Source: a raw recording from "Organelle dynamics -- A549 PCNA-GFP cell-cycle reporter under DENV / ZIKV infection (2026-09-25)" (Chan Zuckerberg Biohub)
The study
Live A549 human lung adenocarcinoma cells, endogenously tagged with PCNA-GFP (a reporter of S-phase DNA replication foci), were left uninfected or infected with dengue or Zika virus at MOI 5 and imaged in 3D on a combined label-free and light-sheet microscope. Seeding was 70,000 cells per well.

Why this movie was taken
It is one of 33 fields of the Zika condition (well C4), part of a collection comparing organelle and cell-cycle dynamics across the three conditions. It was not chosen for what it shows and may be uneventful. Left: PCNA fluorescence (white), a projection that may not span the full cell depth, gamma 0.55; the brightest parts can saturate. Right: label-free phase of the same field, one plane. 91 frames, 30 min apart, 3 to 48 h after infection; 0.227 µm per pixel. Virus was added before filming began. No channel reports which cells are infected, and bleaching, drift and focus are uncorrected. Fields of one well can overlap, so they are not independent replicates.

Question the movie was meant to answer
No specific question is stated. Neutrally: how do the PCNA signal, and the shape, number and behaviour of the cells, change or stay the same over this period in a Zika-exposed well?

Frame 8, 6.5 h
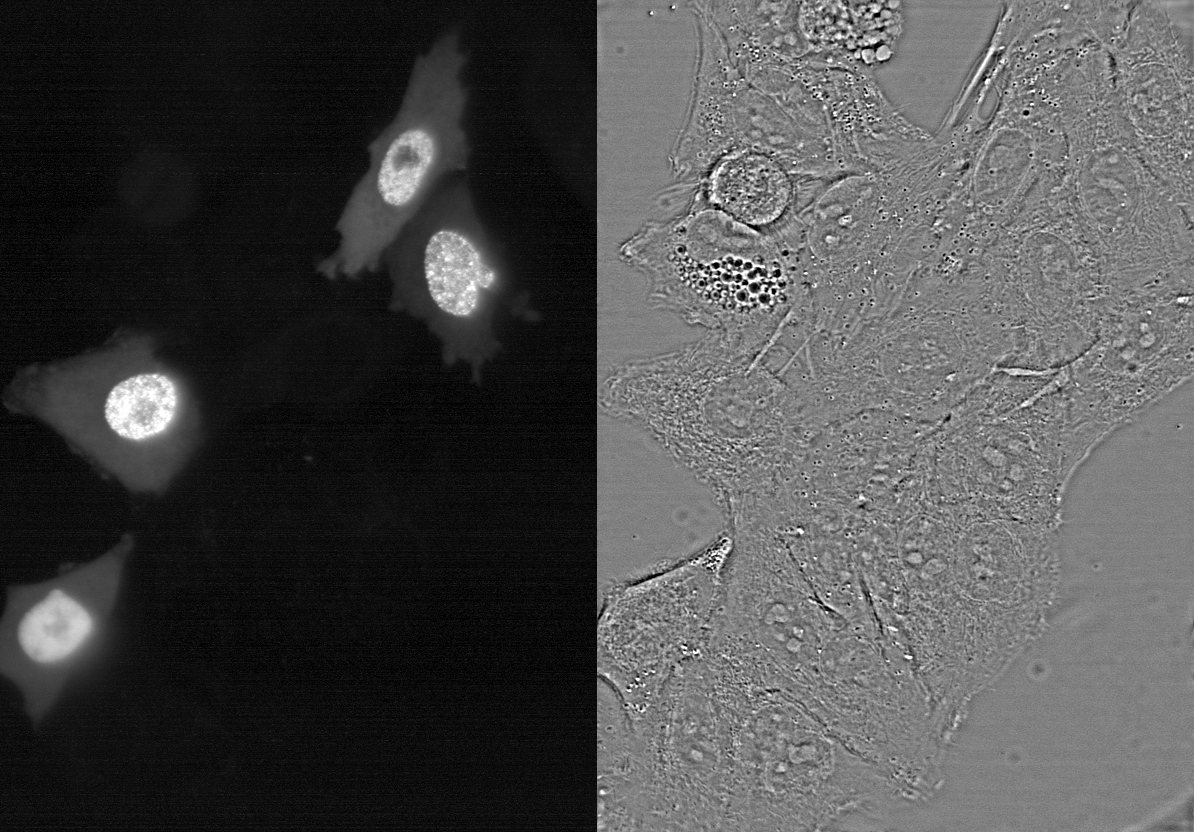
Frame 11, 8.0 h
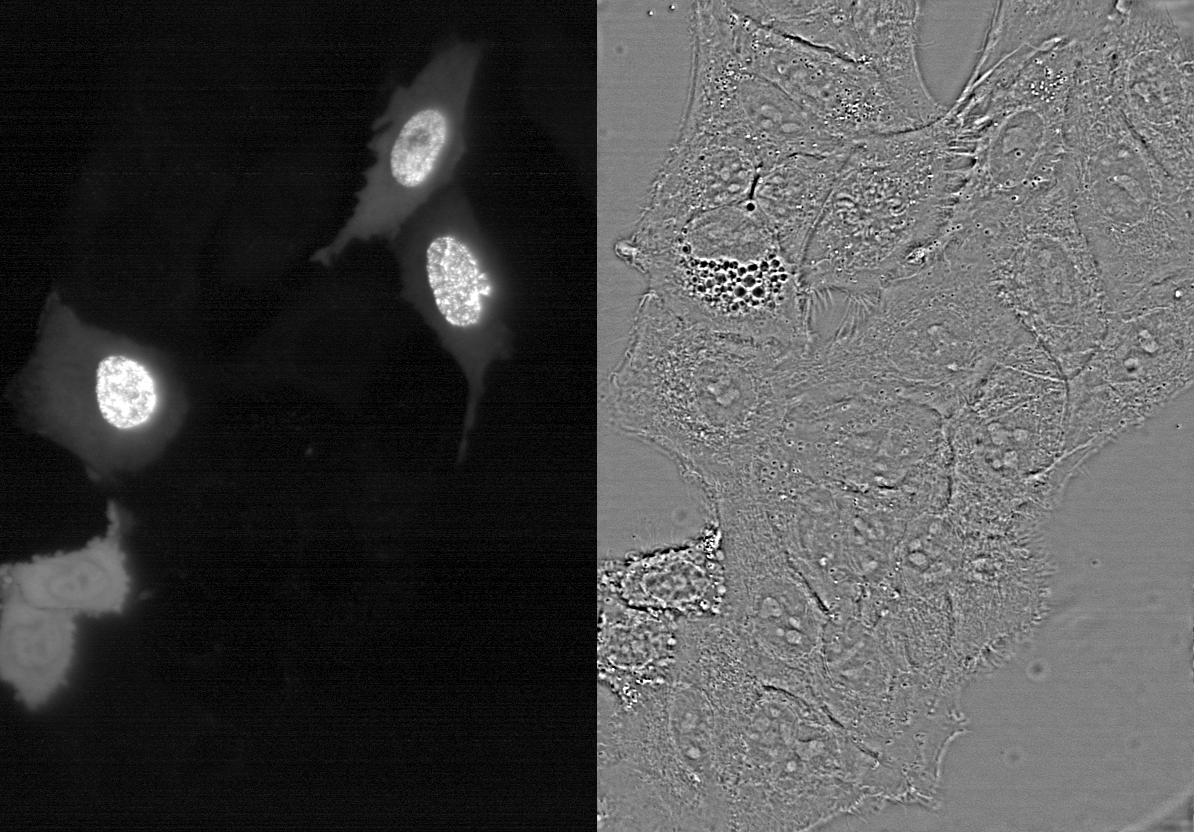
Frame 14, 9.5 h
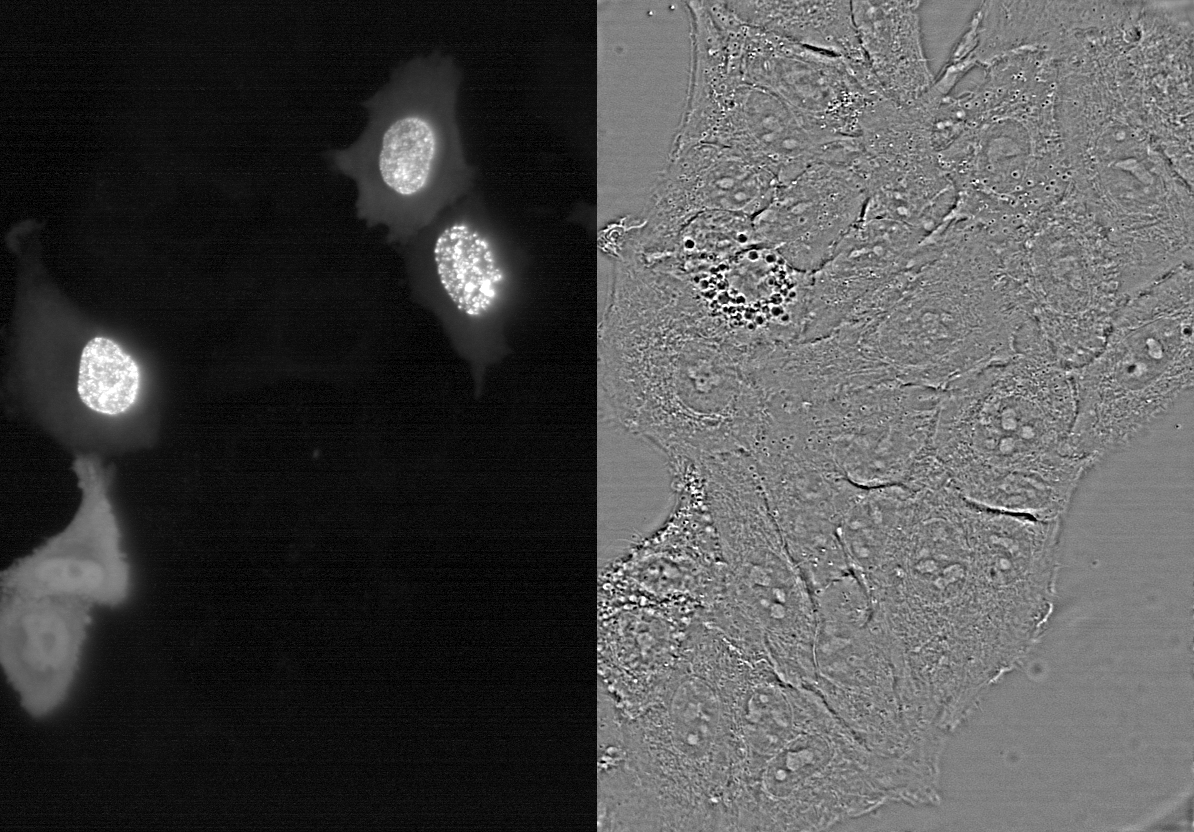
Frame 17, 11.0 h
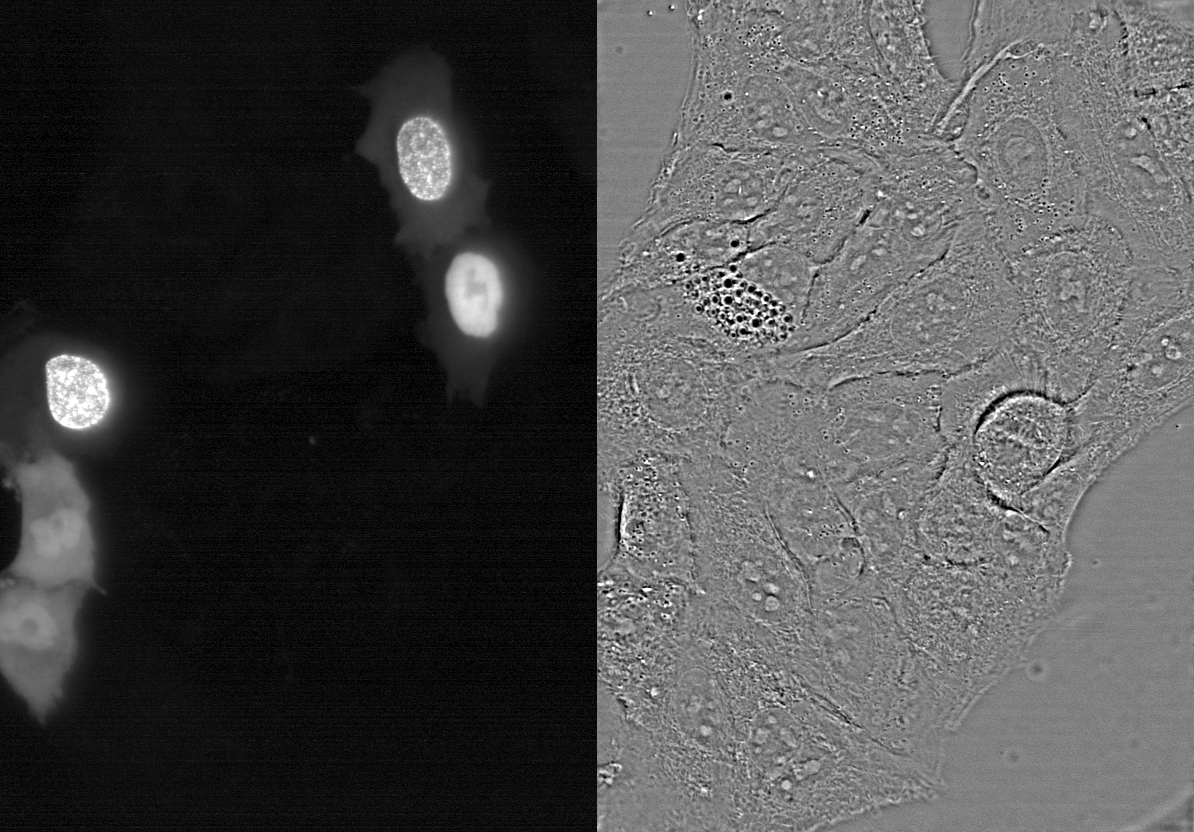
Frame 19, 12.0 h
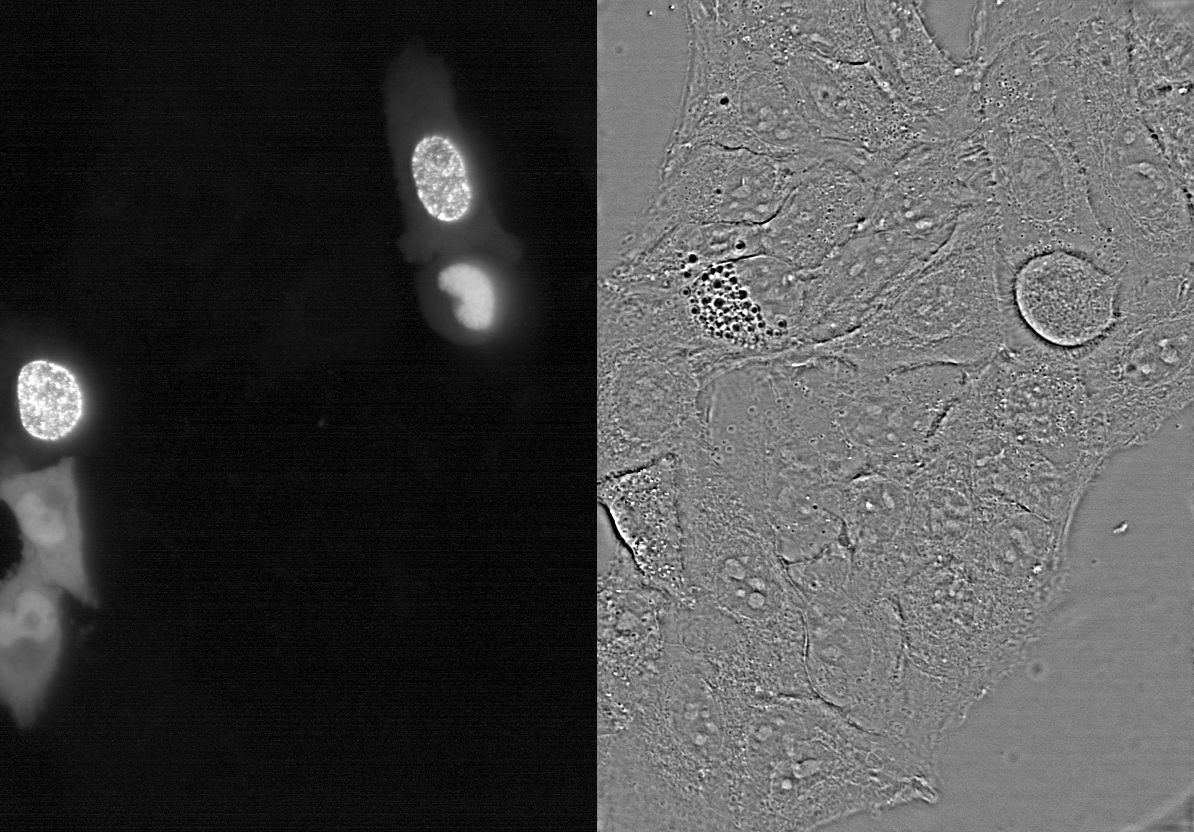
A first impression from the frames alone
The gap between the end of DNA replication and mitosis lengthens from about 1.5 h to 3-5 h late in the movie. Seen: the first three labelled cells round within about 1-1.5 h of losing PCNA foci (near 5.5, 11 and 14.5 h). Later, the left-edge cell takes about 3 h, the upper-right daughter about 5 h, and the middle daughter waits about 5 h and then fragments. Every late interval exceeds every early one. Inference: a G2 checkpoint may be engaging more strongly as exposure continues, from unrepaired replication damage, viral interference or accumulated light dose. The main alternative is that dimmer foci late in the movie drop below detection earlier, which inflates apparent G2. There are only six cells, and some are related.

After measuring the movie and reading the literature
Late pre-division waits overlap those of uninfected cells
In one Zika-exposed field the three later cells waited longer after DNA copying than the three early ones, but waits this long also occur in uninfected cells, so six cells cannot show that exposure causes a growing delay.

What cannot be settled comes first. Nothing labels infection, damage or checkpoint activity, no lower-light film exists, and only three Zika cells rounded after losing foci later than 33 h. The cause is untested.

PCNA is focal while DNA is copied, smooth in G2, and spills into the cytoplasm when the nuclear envelope breaks down. The gap between last foci and rounding estimates G2.

The first reader's numbers hold. Three early cells rounded 1.5-2 h after losing foci. Later, the left-edge cell took 3.5 h, the upper-right daughter about 5.5 h (4-6.5 h possible), and the middle daughter waited 6 h and fragmented. All three late waits exceed all three early ones; two ended in rounding.

Could the images create this? Sampling adds half an hour of error. Dimming early frames five-fold barely changes the texture index, and late uninfected nuclei show strong foci. Projection cannot easily alter envelope breakdown or the sharp loss of foci in 36 of 38 tracks. Blur or limited depth could flatten foci in the other two, the upper-right and middle daughters; that was not tested.

Uninfected cells weaken the inference. Their 23 gaps have a median of 3.25 h and a range of 1.5-6.25 h, covering all six values here, without a trend (rho -0.09). A Zika cell in field 0031 waited at least 4.5 h early on.

Other measurements go against dismissing it. The 13 rounded Zika cells lengthen with time (rho 0.75, p=0.003), and adding excluded cells gives 0.44-0.71, below p=0.05 in three of four versions. Late Zika median is 3.5 h against 2.5 h late uninfected, and 5.5 and 6 h exceed the late uninfected maximum of 5 h. Yet the slope difference gives p=0.09, the eight cells outside this field span only 2-3 h, early Zika gaps are the unusually short part, and kinship makes every p value optimistic.

The two longest waits here belong to the only two of 38 tracks without the late-S texture peak, a peak published for endogenous PCNA (PMC5464964). The middle daughter also spent about 17.5 h in S. Long S is not unique to it: uninfected cells in 0092 took roughly 14-15 h.

The record reports no timing. In Zika-infected neural progenitors, damage did not activate Chk1 or Chk2 (PMC9093132). Verdict: a real pattern in six cells, most economically normal G2 variation (about 50%); a Zika-linked increase (about 20%) is neither shown nor excluded.

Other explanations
1. Abnormal replication or nuclei in particular daughters delay G2 (about 25%). For: the two longest waits of this field, 2 of 2, are the only 2 of 38 tracks without a late-S peak; the middle daughter has a lobed nucleus, about 17.5 h of S (cell C about 9 h), and fragments. Against: uninfected cells with normal peaks wait 5-6 h; binucleate-origin uninfected cells in 0092 also had a long S, roughly 14-15 h, yet waited 2-2.5 h, and a lobed binucleate one waited about 1.5-2 h.
2. Zika exposure lengthens G2 with time (about 20%). For: the Zika-only trend and the late medians above; 0031 c. Against: slope difference p=0.09; only 3 late rounded cells, 2 from this field; outside it the range is 2-3 h; 0031 z and c waited long early. Needs an infection label, gammaH2AX and ATR or WEE1 inhibition: none available here.
3. Accumulated light dose (about 3%). Against: no trend in uninfected cells under the same schedule. No lower-dose film available.
4. Foci lost to dimming, blur or projection (about 2% as the full explanation). Dimming excluded for normal foci; blur and projection depth not tested, and they could matter for the two low-texture daughters.

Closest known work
Nearest opened: PMC5464964 (passages), endogenous PCNA reporter whose granularity is maximal at the end of S and marks S/G2. Same readout and same pattern as 36 of 38 tracks; no virus.
PMC9093132 (passages): Zika-infected human neural progenitors accumulate DNA damage without Chk1/Chk2 activation and enter mitosis unscheduled. Same virus; other cell type, fixed and biochemical assays, opposite direction to a stronger checkpoint. It does not settle A549 cells.
Not opened, abstracts only: PMC5077699, G1, S and G2 vary between single cells while mitosis is constant; PMC9606669, says Zika induces double-strand breaks in neural progenitors; PMC10620154, strong illumination prolongs mitosis.
Left as new: at most a suggestive late increase in three Zika fields, and two daughters without a late-S peak. Neither is established.

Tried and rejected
Bleaching hiding normal foci: rejected by the dimming test, which was run on gamma-compressed 8-bit display data and models neither blur nor saturation. Repeated or spliced frames: none evident, frame differences stay at 13-19. Light dose as a general cause: no uninfected trend. First-draft statement that late Zika values are not above uninfected: withdrawn, since 5.5 and 6 h exceed the late uninfected maximum of 5 h. Cells focus-free at frame 1 cannot be timed, which removes long early gaps in both conditions; the end of the film removes long late ones. Nuclei smooth throughout, such as one in 0092, were not scored. Track 0168 e merged with a neighbour and was read by eye. A check had 21 uninfected gaps; a check has 23 after splitting a pair and adding 0168 e. Not done: dengue, blinded rescoring, lineage-aware statistics.

